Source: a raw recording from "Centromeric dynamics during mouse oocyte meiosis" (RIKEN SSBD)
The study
Confocal time-lapses of mouse oocytes in meiosis, following SUMO, PIAS ligases, Sgo2 and PP2A at centromeres, and centromeric cohesion.

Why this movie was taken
It is one of a set of recordings of tagged SUMO2 or SUMO3 in conjugatable (gg) or non-conjugatable (ga) form, and of UBC9, the SUMO-conjugating enzyme, presumably to compare their localisation. This oocyte expresses SUMO2gg, going by the folder name. Green is the tagged SUMO2; magenta is unnamed but probably H2B-mCherry (chromosomes). No drug or other treatment is recorded. It is a single two-colour panel, a maximum projection of 10 planes 2.7 µm apart, so depth is lost and overlap in the image need not mean contact. There are 111 frames about 6.62 min apart, from 0 to 727.7 min; the field is 30 µm (0.085 µm per pixel). The meiotic stage at the first frame is not recorded, and this is probably one of two consecutive parts. Three frames are missing and black. Whole-field jumps are probably re-centring. Contrast is fixed for this movie alone, a weak channel may be mostly background, and bleaching is uncorrected.

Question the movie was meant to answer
Where, if anywhere, is tagged conjugatable SUMO2 detected relative to the chromosomes, and does this change over the recording?

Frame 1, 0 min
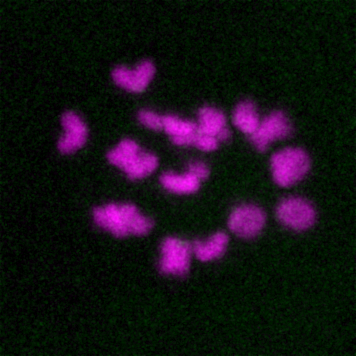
The oocyte appears to be in early meiosis I, probably prometaphase I after nuclear envelope breakdown, with its chromosomes condensed but not yet aligned. The presumed H2B label shows separate compact bodies, many V-shaped, lobed or round and about 3-4 µm across, as expected of bivalents seen from different angles. They are spread over roughly 20 µm with no metaphase plate. Mouse oocytes carry 20 bivalents, each a pair of homologues held by crossovers and by cohesin along the arms; fewer bodies are distinct here, probably because some overlap in projection. Normally a spindle, unlabelled here, gathers the bivalents, separase cleaves arm cohesin at anaphase I, and Sgo2-PP2A protects centromeric cohesin until meiosis II.

SUMO2 is a small protein that UBC9, often helped by PIAS ligases, attaches to target proteins. The gg form retains the C-terminal diglycine needed for attachment, so this oocyte tests whether conjugatable SUMO2 gathers at chromosomes or centromeres, though localisation alone cannot prove conjugation. At present SUMO2 is weak and mostly diffuse, but about 20% brighter in the round region holding the bivalents than in the cytoplasm outside it, with no sharp nuclear edge. Small patches lie on several bivalents, the strongest on one at the lower edge of the group; they are probably local SUMO2 but cannot be assigned to centromeres.

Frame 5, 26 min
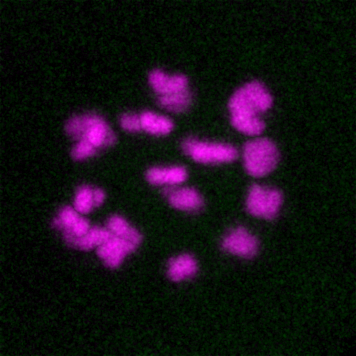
The bivalents are still in prometaphase I, moving independently without congressing to a plate. Over 26 min they change neighbours and orientation: one from the lower edge travels several micrometres to join a cluster at the lower left, two at the left come together, and a pair near the centre resolves into two bodies. Most now lie around the rim of a loose ring, with a few elongated ones inside it. Movement in different directions cannot be explained by re-centring alone and probably reflects motors and growing microtubules acting before stable kinetochore attachments form. In other mouse oocytes, bivalents collect around the early spindle as a belt; this ring could be the start of one, but a shell seen in projection would look similar.

SUMO2 remains weak, but by 20-26 min it fills a round domain containing the bivalents, about 40-45% brighter than the cytoplasm just outside. This is probably soluble SUMO2 in the organelle-poor space where the spindle forms rather than SUMO2 on chromosomes. The pale patch noted earlier reappears on the same moving bivalent until about 20 min, favouring real local SUMO2, but it is not distinct at 26 min and cannot be assigned to a centromere.

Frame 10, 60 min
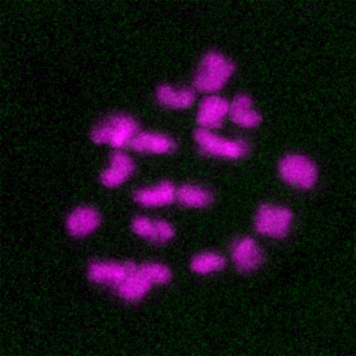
The bivalents are still in prometaphase I and are being moved and turned individually rather than congressing. One separates from the lower-left cluster by 33 min and moves inward by 40 min, while those along the upper rim split into distinct bodies and then regroup as four neighbours by 53 min. The set now spans about 21 µm, slightly more than before, and its ring is looser, which weakens the earlier suggestion of a forming belt. As overlaps clear, roughly 18-20 bodies can be distinguished, supporting a full set of 20 intact bivalents.

Several bivalents now lie elongated along roughly the same axis, including the lower one that looked round at 26 min. This may mean that opposing spindle forces are beginning to orient homologous kinetochores, but several on the opposite rim remain rounded, and viewing angle could contribute.

SUMO2 stays weak and mostly diffuse around the bivalents. A faint patch shows at 33-40 min in the lower-left cluster, which the earlier patch-bearing bivalent had joined, and another on an upper-rim bivalent at 46 min. None stands out at 60 min, so any local SUMO2 is intermittent and centromeric enrichment remains unsupported.

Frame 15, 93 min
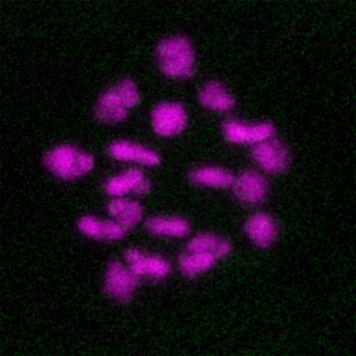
The oocyte is still in prometaphase I: its bivalents are being shuffled between neighbours and turned, but not drawn into a plate. One leaves the lower-left cluster by about 66 min and pairs with an elongated bivalent along the lower rim by 86 min, while another separates from the upper-left group around 79 min and then joins a different neighbour. The set still spans about 21-22 µm, so it has not compacted, and roughly 20 bodies give no sign that homologues have separated.

The shared tilt noted earlier persists and becomes clearer. Most inner bivalents are now slender rods lying roughly parallel, even as some shift several micrometres. This strengthens the idea that opposing pulls, probably on the two homologous centromere ends, are orienting and stretching them along a forming spindle axis before congression. Rim bivalents on the right remain rounded, perhaps not yet under such tension or seen end-on.

SUMO2 stays near background, with no repeatable focus on a bivalent.

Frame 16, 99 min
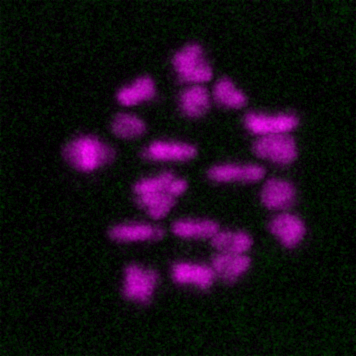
The bivalents are still in prometaphase I, but they are falling into a common orientation before gathering at a plate. Six or so rods, at 93 min tilted by differing amounts, now lie almost parallel, including one on the upper right rim. One inner rod also lengthens from about 4 to almost 5 µm. Because neighbours also move independently, simple rotation of the whole set explains this poorly. It fits increasing opposing pulls on homologous centromeres along one spindle axis, although a bivalent tipping into the imaging plane would also look longer.

Position lags behind orientation: the rods remain scattered along their shared axis and the set still spans about 21-22 µm. An upper-left pair separates into two bodies, an inner round bivalent shifts 1-2 µm toward the uppermost one, and a lower bivalent leaves its left-hand neighbour for a pair on its right. Several rim bivalents remain rounded.

SUMO2 stays near background, with no focus at the rod ends, where the stretched centromeres would be expected.

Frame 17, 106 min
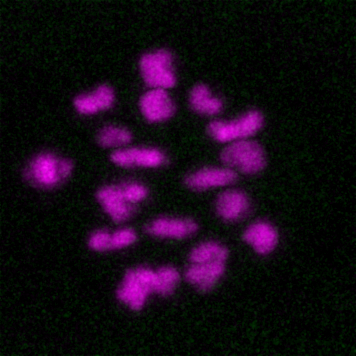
Opposing pulls on the bivalents do not appear to have settled into steady tension: the common orientation of the rods loosens slightly. The upper-right rod, straight at 99 min, bends into a shallow V, the lower-left rod becomes notched in the middle, and the one right of centre tilts and shortens a little. The inner rod stays long and keeps its direction. The "increasing" pull inferred at 99 min is therefore better read as fluctuating tension, although tilting in depth could also shorten a rod. In other mouse oocytes, prometaphase I kinetochores repeatedly lose and remake attachments, which probably explains this.

After allowing for a shared shift of nearly 3 µm, probably re-centring, the lowest left bivalent has moved 2-3 µm to meet its neighbour, and a dim upper-left one 1-2 µm toward the inner rod. The set still spans about 22 µm, with no plate.

SUMO2 stays near background, without a distinct centromeric focus.

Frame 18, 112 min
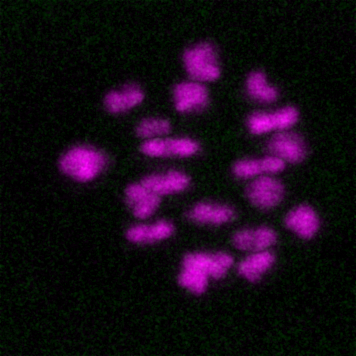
Opposing pulls on the bivalents are probably strengthening again on several of them, so the shared orientation loosened at 106 min partly recovers, while congression still has not begun. The upper-right bivalent straightens from its shallow V, and the inner-left cluster resolves enough to show one bivalent lying along the common axis. The overlapping lower-right pair opens into two bodies, the upper now aligned with the rods.

The long inner rod and the one right of centre each become two-lobed with a faint waist. This probably shows the paired homologues being drawn toward opposite sides while still linked, since the halves remain joined; rolling about the long axis could look similar. Such rapid recovery supports fluctuating tension.

After a shared shift of about 3.5 µm, probably re-centring, the upper-right V-shaped bivalent and the lowest group have moved over 1 µm toward the right rim. The set remains about 22 µm wide along the rods' axis.

SUMO2 stays near background, with no focus at the rod ends.

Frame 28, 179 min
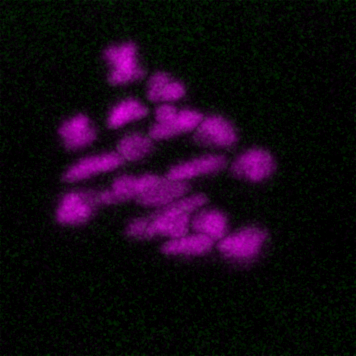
The oocyte appears to be entering late prometaphase I: opposing pulls now stretch several bivalents more strongly, and congression is beginning, though no plate exists. Until about 146 min the bivalents mainly shuffle around an open centre. From about 159 min several inner ones become thin, smooth rods, the clearest nearly 6 µm long against about 5 µm before, and crowd into that centre. Because several lengthen together, tipping into the imaging plane is a weaker explanation; the spindle has probably become more strongly bipolar, with more homologous centromeres held from opposite sides. The rods' common axis also tilts by 20-30°, probably as the spindle or oocyte rotates.

Along that axis the set narrows from about 22 to 19 µm, as the once isolated left bivalent closes on its neighbours. Rounded bivalents remain at both ends, probably not yet bioriented or seen end-on. Nothing shows homologues separating, although overlap prevents a full count.

SUMO2 stays near background, even as the bivalents stretch, with no focus at the rod ends.

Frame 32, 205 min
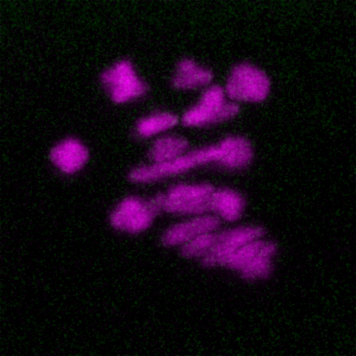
Congression has become clear: opposing pulls now gather most bivalents into a broad belt across the spindle axis. The inner-left rod and the lower-left round bivalent move toward the middle and the right-hand round bivalent moves in to meet them, mostly between 192 and 198 min. Excluding one straggler, the group narrows along the rods' axis from about 19 to 14 µm but stays about 19 µm wide across it, as expected of an early plate rather than general compaction.

The round bivalent on the left is left behind, about 4 µm from its nearest neighbour, so the closing-in noted at 179 min did not last for every bivalent on that side. It is probably held near one pole, not yet bioriented. An upper-right round bivalent also slides several micrometres along the belt's edge. The apparent 8 µm rod is two bivalents overlapping end to end, not one hugely stretched.

SUMO2 stays near background, with no focus on aligned or straggling bivalents.

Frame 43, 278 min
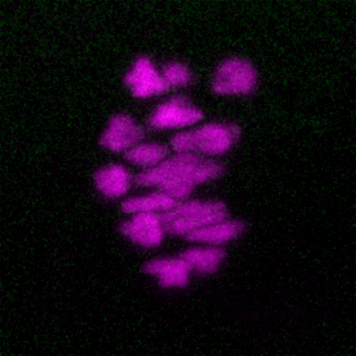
Congression has continued, bringing the oocyte close to metaphase I, although its plate is still broad. The straggling left bivalent is drawn in, mostly by 238 min, with some back-and-forth against its neighbours, and now sits at the belt's edge. It has probably gained pull from the opposite pole, but still looks round, so biorientation is unproven. Including it, the set narrows along the rods' axis from about 19 to 13 µm while remaining about 19 µm across the belt.

The belt and rods turn together by roughly 10-15°, suggesting that the whole spindle rotates. Alignment is not settled: an upper-left rod becomes rounder and moves to the belt's left edge after 251 min, and the upper-right round bivalent joins its neighbours, then separates again by 265 min. Attachments there are probably still being corrected. The rods do not lengthen further, and nothing shows homologues separating.

SUMO2 stays near background, with no focus on the incoming bivalent or at the rod ends.

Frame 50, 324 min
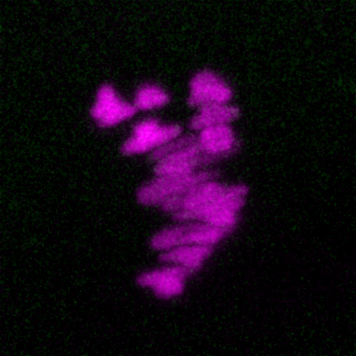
The oocyte is nearing metaphase I: opposing pulls have packed most bivalents into a stack of nearly parallel rods across the spindle axis, though alignment at one end is incomplete. The main stack narrows along the rods' axis from about 13 to 9 µm by 304-311 min, and the round left-edge bivalent moves in among the rods between 284 and 304 min. It has probably gained balanced pull, although overlap in depth hides its orientation.

Three bivalents at the upper end stay outside the stack. The brightest swings away from its small neighbour by 318 min and nears it again by 324 min, while two bodies at the stack's upper right become distinct below the large round one. Attachments there are probably still being corrected. The rods tilt by roughly 15-20° after 304 min, suggesting spindle rotation.

Nothing shows homologues separating, so arm cohesion probably still holds. SUMO2 stays near background, with no focus on aligned or unaligned bivalents.

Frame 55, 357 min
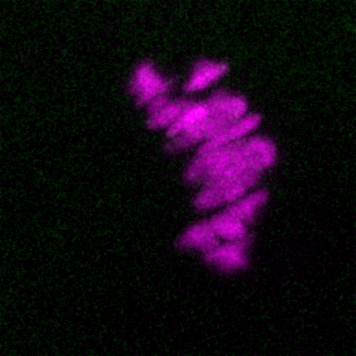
The oocyte remains near metaphase I: pulls along the spindle axis keep most bivalents in parallel, but attachments at both ends of the plate still seem to be corrected. At the upper end, the outlying left bivalent nears the plate's midline, from roughly 4-5 to 2-3 µm, and forms a continuous row with its neighbours. The uppermost right-hand body alternates between elongated and rounded, ending as a rod parallel to the stack, probably because tension or tilt in depth fluctuates.

The lower end loosens instead: its compact tip, briefly separated from the stack around 344 min, opens by 357 min into several bodies around a small gap, one displaced toward the left pole. Rods and belt turn together by about 15°, mostly after 344 min, strengthening the case for whole-spindle rotation. Rounded, sometimes ring-like bodies within the stack may be bivalents seen end-on.

Nothing shows homologues separating. SUMO2 stays near background, without a chromosomal focus.

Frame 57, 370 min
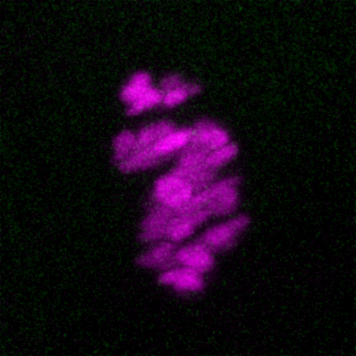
The oocyte is still near metaphase I, and its plate is being remodelled rather than settling, with attachments probably still being corrected. At the upper end the continuous row noted at 357 min lasts only briefly: by 364 min the outlying left bivalent is clear of the stack and looks V-shaped. By 370 min it lies about 3 µm from its right-hand neighbour, against roughly 5 µm before, and a dark gap separates both from the stack. That neighbour now shows a dim part beside a bright rod, perhaps two bivalents that had overlapped.

Within the stack, a bright round body probably slides 1-2 µm toward the left pole between 364 and 370 min, as if opposing pulls were briefly unequal, though overlap makes its identity uncertain. At the lower end the left-displaced bivalent falls back in line with the stack's edge, so that loosening was partly reversed.

The rods stay broadly parallel and nothing shows homologues separating, so arm cohesion probably holds. SUMO2 remains near background, with no chromosomal focus.

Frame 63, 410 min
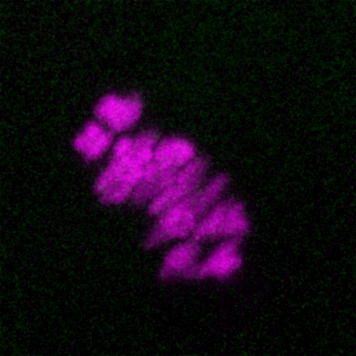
The oocyte remains near metaphase I, its plate holding overall while single bivalents are still being corrected. The round bivalent that had begun sliding toward the left pole continues that way, stands partly outside the stack by 390 min, about 2-3 µm further out than at 370 min, then is drawn back to the stack's edge by 404 min. This out-and-back course strengthens the idea of briefly unequal pulls, probably from losing and remaking an attachment, although its kinetochores cannot be seen and overlap hides it at the end.

The two upper outliers stay together as the dark gap between them and the stack narrows, mainly after 397 min, but they still look rounded or lobed and are not integrated. Two bodies at the lower end again open around a gap. Rods and belt turn together by roughly 20°, mostly after 397 min, consistent with further spindle rotation.

The main stack stays about 9 µm deep, and nothing shows homologues separating. SUMO2 remains near background, including on the displaced bivalent.

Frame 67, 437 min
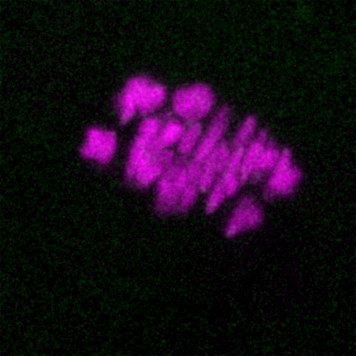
The oocyte is still near metaphase I, but its plate is loosening rather than settling, as several edge bivalents are pulled toward opposite poles. The two upper outliers part from about 3 to 5.5 µm, mostly between 423 and 430 min, leaving a square one isolated on the left-pole side and a bent one nearer the other pole. A round bivalent then leaves the stack's upper edge between 430 and 437 min, and the two lower-end bodies move apart more gradually. Counting these, the set spans roughly 13 µm along the spindle axis.

The parting bodies are probably whole bivalents with unequal or lost attachments: each is about bivalent-sized, and the rods between them remain long and intact, so this does not look like anaphase. The rods turn by about 20° and resolve more clearly, consistent with further spindle rotation.

SUMO2 begins to gather weakly on the plate. Its chromosomal signal rises from about 1.35 to 1.6 times that of the cytoplasm alongside, and by 437 min about a dozen faint foci are scattered over the bivalents. H2B rises much less, so overlap of rods is a weak explanation, but the foci are too faint to assign to centromeres. Faint patches far from the plate from 423 min, roughly along the rods' axis, might mark a spindle pole but are too weak to interpret.

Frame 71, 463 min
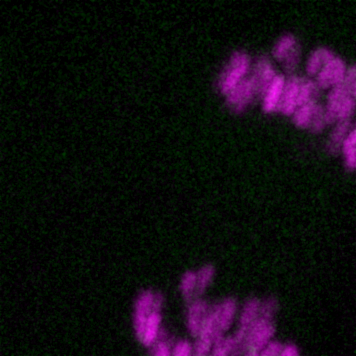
The oocyte has gone through anaphase I: arm cohesion has been lost, and the homologues have separated into two sets. At 450 min the chromosomes still form one plate, with several rods reaching roughly 7 µm. This may be a final stretch or end-to-end overlap. By 463 min a clear gap of about 14 µm lies between two facing groups, with the split along the rods' former axis. Separation therefore took under about 13 min, with its course unseen. Separase cleavage of arm cohesin probably triggered it, and spindle elongation probably helped separate the groups.

Each set contains smaller, dimmer bodies, many paired or V-shaped, as expected of sister chromatids still joined at protected centromeres. A small two-lobed body trails the lower set toward the gap. Some bivalents still looked unaligned at 450 min; mouse oocytes are known to tolerate this at anaphase onset (PMC3898714). Both sets are cropped, so equal segregation cannot be checked.

SUMO2 is now modestly but repeatably enriched on the chromosomes, at about 1.5-1.6 times the adjacent cytoplasm. At 443-450 min some ten or more foci lie on the plate, the strongest at the outer end of the uppermost bivalent in both frames. Without a centromere marker they cannot be placed at centromeres. The enrichment persists on the separated sets at 463 min, with nothing clear at the midzone.

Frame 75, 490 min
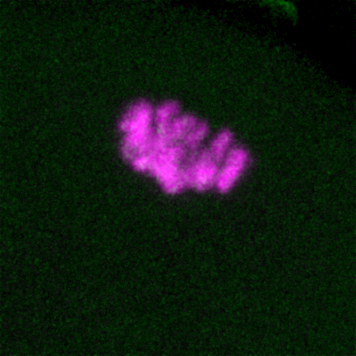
The oocyte is completing meiosis I, and SUMO2 now accumulates clearly in two places: on the retained chromosomes and at the division site. Over 470-490 min SUMO2 on the retained set rises from about 1.5 to 1.8 times the surrounding cytoplasm and comes to outline the chromatin. H2B and cytoplasmic SUMO2 brighten too, partly perhaps through compaction or refocusing, but a rise relative to the adjacent cytoplasm is hard to explain that way. It covers the chromosomes broadly rather than forming separate centromeric spots.

At 476 min a beaded SUMO2 row also lies between the two chromosome sets, perpendicular to the separation axis. By 483 min it is a brighter, shorter arc, though partly cropped, about 11-12 µm beyond the nearest retained chromosomes at the oocyte's edge. This is probably the spindle midzone being squeezed into a midbody as the first polar body pinches off; the dark, cell-free space beside the arc supports cytokinesis. SUMO2 may be attached to midzone proteins there, but location alone cannot prove it.

The set moving out of view probably enters the polar body. The retained set absorbs its trailing body by 470-476 min, then draws in its poleward outliers by 490 min, becoming a compact, still-condensed clump with no nucleus visible.

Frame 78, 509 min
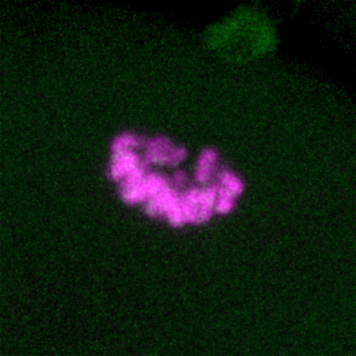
The oocyte is passing from telophase I toward meiosis II: its retained chromosomes open from a clump into a ring without decondensing. By 496 min a gap appears among the inner bodies, and by 509 min it is bordered by a C-shaped rim. The set stays about 11 by 8 µm, so it is rearranging rather than spreading. The chromosomes may be lining up around a spindle axis, as in early prometaphase II in other oocytes, although tilting of an existing ring could also reveal the gap. No nucleus is visible, as expected when meiosis II follows without DNA replication.

SUMO2 coats these chromosomes at close to twice the level of the adjacent cytoplasm, brightest along the dense rim and present on the inner bodies. H2B hardly changes, so this is local SUMO2, but it follows the chromatin broadly and cannot be narrowed to centromeres.

SUMO2 also remains concentrated at the division site. Its structure, now mostly in view, is a fibrous, dim-centred dome or disc about 6 µm across, so the short arc at 483-490 min was largely a cropping effect. It lies about 14 µm from the chromosomes, centre to centre, which strengthens a midzone or midbody remnant. In other mouse oocytes the midbody ring carries a cap bulging toward the polar body in early telophase I (PMC10654508); the dome could be related.

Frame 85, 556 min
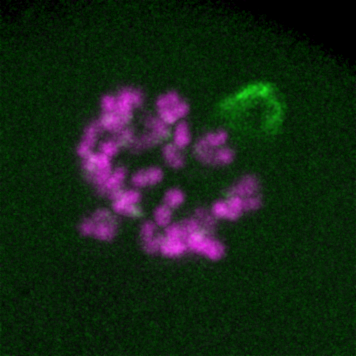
The oocyte has entered prometaphase II: its chromosomes spread and resolve individually without decondensing. Until 529 min they mainly widen the ring's gap; by 542 min the ring loosens, and by 556 min the set spans about 15 by 15 µm, against 11 by 8 µm. Many bodies are two-lobed or V-shaped, as expected of sister chromatids still held at their centromeres. A new spindle is probably pushing and turning them before stable attachment.

SUMO2 on the chromosomes sharpens into foci. The broad coat seen earlier gives way from 529 min to about 13-16 discrete spots, nearly all on chromosomes and often at inner ends or where lobes meet, while the average chromosomal enrichment falls from nearly twofold to about 1.2-fold by 556 min. That number and placement fit one site per chromosome on most of the expected 20, probably centromeric or pericentromeric, but no centromere marker confirms it.

SUMO2 gathers still more strongly at the division-site structure, which brightens into a thick, hollow ring about 7 µm across by 542-549 min, then becomes a dimmer, open arc by 556 min. This may reflect remodelling of the midbody remnant, or part may have left the imaged planes. It also comes to lie inside the oocyte's outline and almost touches the nearest chromosomes in projection.

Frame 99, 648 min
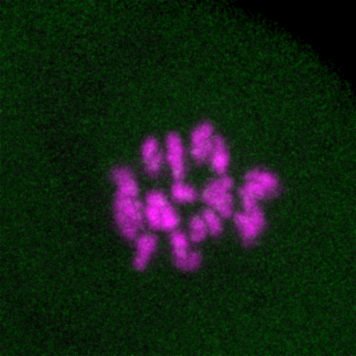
The oocyte has advanced through prometaphase II towards metaphase II: a probably bipolar spindle gathers the chromosomes, although the plate is not settled. They first spread to about 19 µm by 569 min, then form a broad belt by 589 min with one straggler about 4 µm outside; by 602 min it is no longer separate. By 615 min most are parallel rods, as expected if sister centromeres face opposite poles while protected cohesin holds them together. By 635-648 min the rods border a more open, ring-like array, about 14 by 12 µm. Because many rods stay parallel, the belt has probably tilted toward the viewer, though some loosening is possible. Nothing shows sisters separating. Chromosomes at the field's edge at 602-609 min probably belong to the polar body.

The SUMO2 division-site structure overlaps chromosomes faintly at 562-569 min, then returns as a very bright curved band at 576 min and a lobed body about 8 µm long at 582 min, some 6 µm from the nearest chromosome. Its dimming was therefore probably a change of depth or tilt, not disassembly. It leaves the field by 595 min.

Chromosomal SUMO2 foci persist at 562-569 min, about 14-16 of them, then drop to about five by 576-582 min while the cytoplasmic signal holds steady. Faint enrichment of 1.1-1.2-fold remains. The foci are thus lost as the chromosomes begin to congress, although focus may contribute and their centromeric identity is unproven.

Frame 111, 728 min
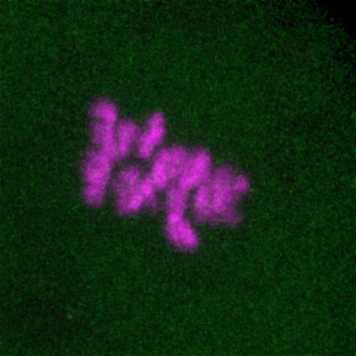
The oocyte is settling towards metaphase II: opposing spindle pulls gather its chromosomes into a compact, though still uneven, belt. The ring's opening persists at 662 min, then closes by 675 min as a broad belt of parallel rods reappears. This fits the earlier idea of a tilting belt, although chromosomes also change neighbours. The round outlier on the right joins the group by 701 min. By 728 min the belt's central part is about 6 µm deep, reaching 9 µm at its left end, and the belt is more oblique, probably from spindle rotation.

A chromosome body at the lower edge, already prominent at 701 min, still protrudes, so its attachments may be unbalanced. Nothing shows sister separation; in other mouse oocytes, centromeric cohesion holds during metaphase II arrest until fertilisation.

SUMO2 is now diffuse through the cytoplasm, clearly above the empty space outside the oocyte, and only about 1.1 times higher over the chromosomes, without distinct foci. The coat seen around telophase I and the foci of early prometaphase II have therefore not returned as the plate forms, and the division-site structure is out of view.

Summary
The oocyte passed from prometaphase I to near metaphase II. A shorter recording, apparently of this oocyte, ends with almost the same bivalent layout more than 100 min after SUMO2 left the nucleus, which supports the starting stage. At first, spindle forces shuffled bivalents across about 20-22 µm. Many became parallel rods by 93-99 min, suggesting opposing pulls on homologous centromeres, but congression was clear only by 205 min. The main plate packed to about 9 µm deep by 304-311 min, while edge bivalents kept moving out and back, probably as attachments were corrected. Between 450 and 463 min homologues separated, implying loss of arm cohesion; paired or V-shaped bodies suggested that sisters stayed joined at protected centromeres. The retained set clumped by 490 min, opened into a ring by 509 min and resolved into individual chromosomes by 556 min without visibly decondensing. They re-formed a belt by 589 min, which later opened, probably by tilting, and was compact but uneven at 728 min. The spindle, kinetochores and cohesin were unlabelled, so their roles are inferred from chromosome behaviour.

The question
SUMO2 was detected on the chromosomes, and this changed with stage. In early prometaphase I it was weak, filling a round domain around the bivalents (0-60 min) with occasional patches, and it was lowest at about 180-300 min. It rose on the plate from 417-450 min, with ten or more faint foci, and coated the retained chromosomes at nearly twice the adjacent cytoplasm by 496-516 min. At 529-569 min the coat resolved into about 13-16 foci, often at inner ends or between lobes, and most were gone by 576-582 min. At 728 min SUMO2 was diffuse, only about 1.1-fold higher over chromosomes. In the same measure, non-conjugatable SUMO2 and SUMO3 oocytes stayed at about 0.9-1.2-fold, while a second conjugatable SUMO2 oocyte had 1.4-3.2-fold enrichment throughout. Chromosomal SUMO2 therefore probably reflects conjugation, though the level varies between oocytes. H2B bleed-through is unlikely: in a non-conjugatable SUMO2 oocyte, bright chromosomes outside the cytoplasm gave no SUMO2 signal. The foci may be centromeric, but no centromere marker proves it.

A second, brighter accumulation formed at the division site: a beaded row at 476 min, a dome or disc by 509 min, a ring at 542-549 min and a bright lobed body at 582 min, leaving view by 595 min.

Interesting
1. Chromosomal SUMO2 peaked between telophase I and early prometaphase II, changing from a coat to foci and fading as congression began. SUMO may mark pericentromeric proteins while new attachments form; in budding yeast, pericentromeric shugoshin is SUMOylated and this supports biorientation (PMC8094117). I am confident of the timing, moderately confident of a pericentromeric position and unsure of function. Co-label centromeres and Sgo2, compare the non-conjugatable form under matched imaging, and block SUMO activation after anaphase I.

2. SUMO2 formed a ring up to 7 µm across at the probable midbody. Mouse oocyte midbodies have a modified ring with a cap (PMC10654508). I am confident of the accumulation, fairly confident of its identity and unsure of its function. Non-conjugatable SUMO2 also gave a weaker signal at the division bridge, so conjugation may not explain all of it. Co-label tubulin and MKLP1 and compare both forms.

3. Some bivalents looked unaligned until 450 min, yet homologues had separated by 463 min. The spindle checkpoint may have been satisfied despite incomplete alignment, as known in mouse oocytes (PMC3898714). Confidence is moderate, because projection hides depth and both sets were cropped. Track kinetochores with Mad2 in three dimensions at shorter intervals, then count chromosomes in both products.

4. Rods shared an orientation by 93-99 min, roughly 100 min before clear congression. Spindle forces may orient bivalents before positioning them, perhaps through unstable attachments. Confidence is moderate for the order and low for the mechanism. Image kinetochores and microtubules together, test cold-stable attachments at both stages, and perturb the congression motor CENP-E.

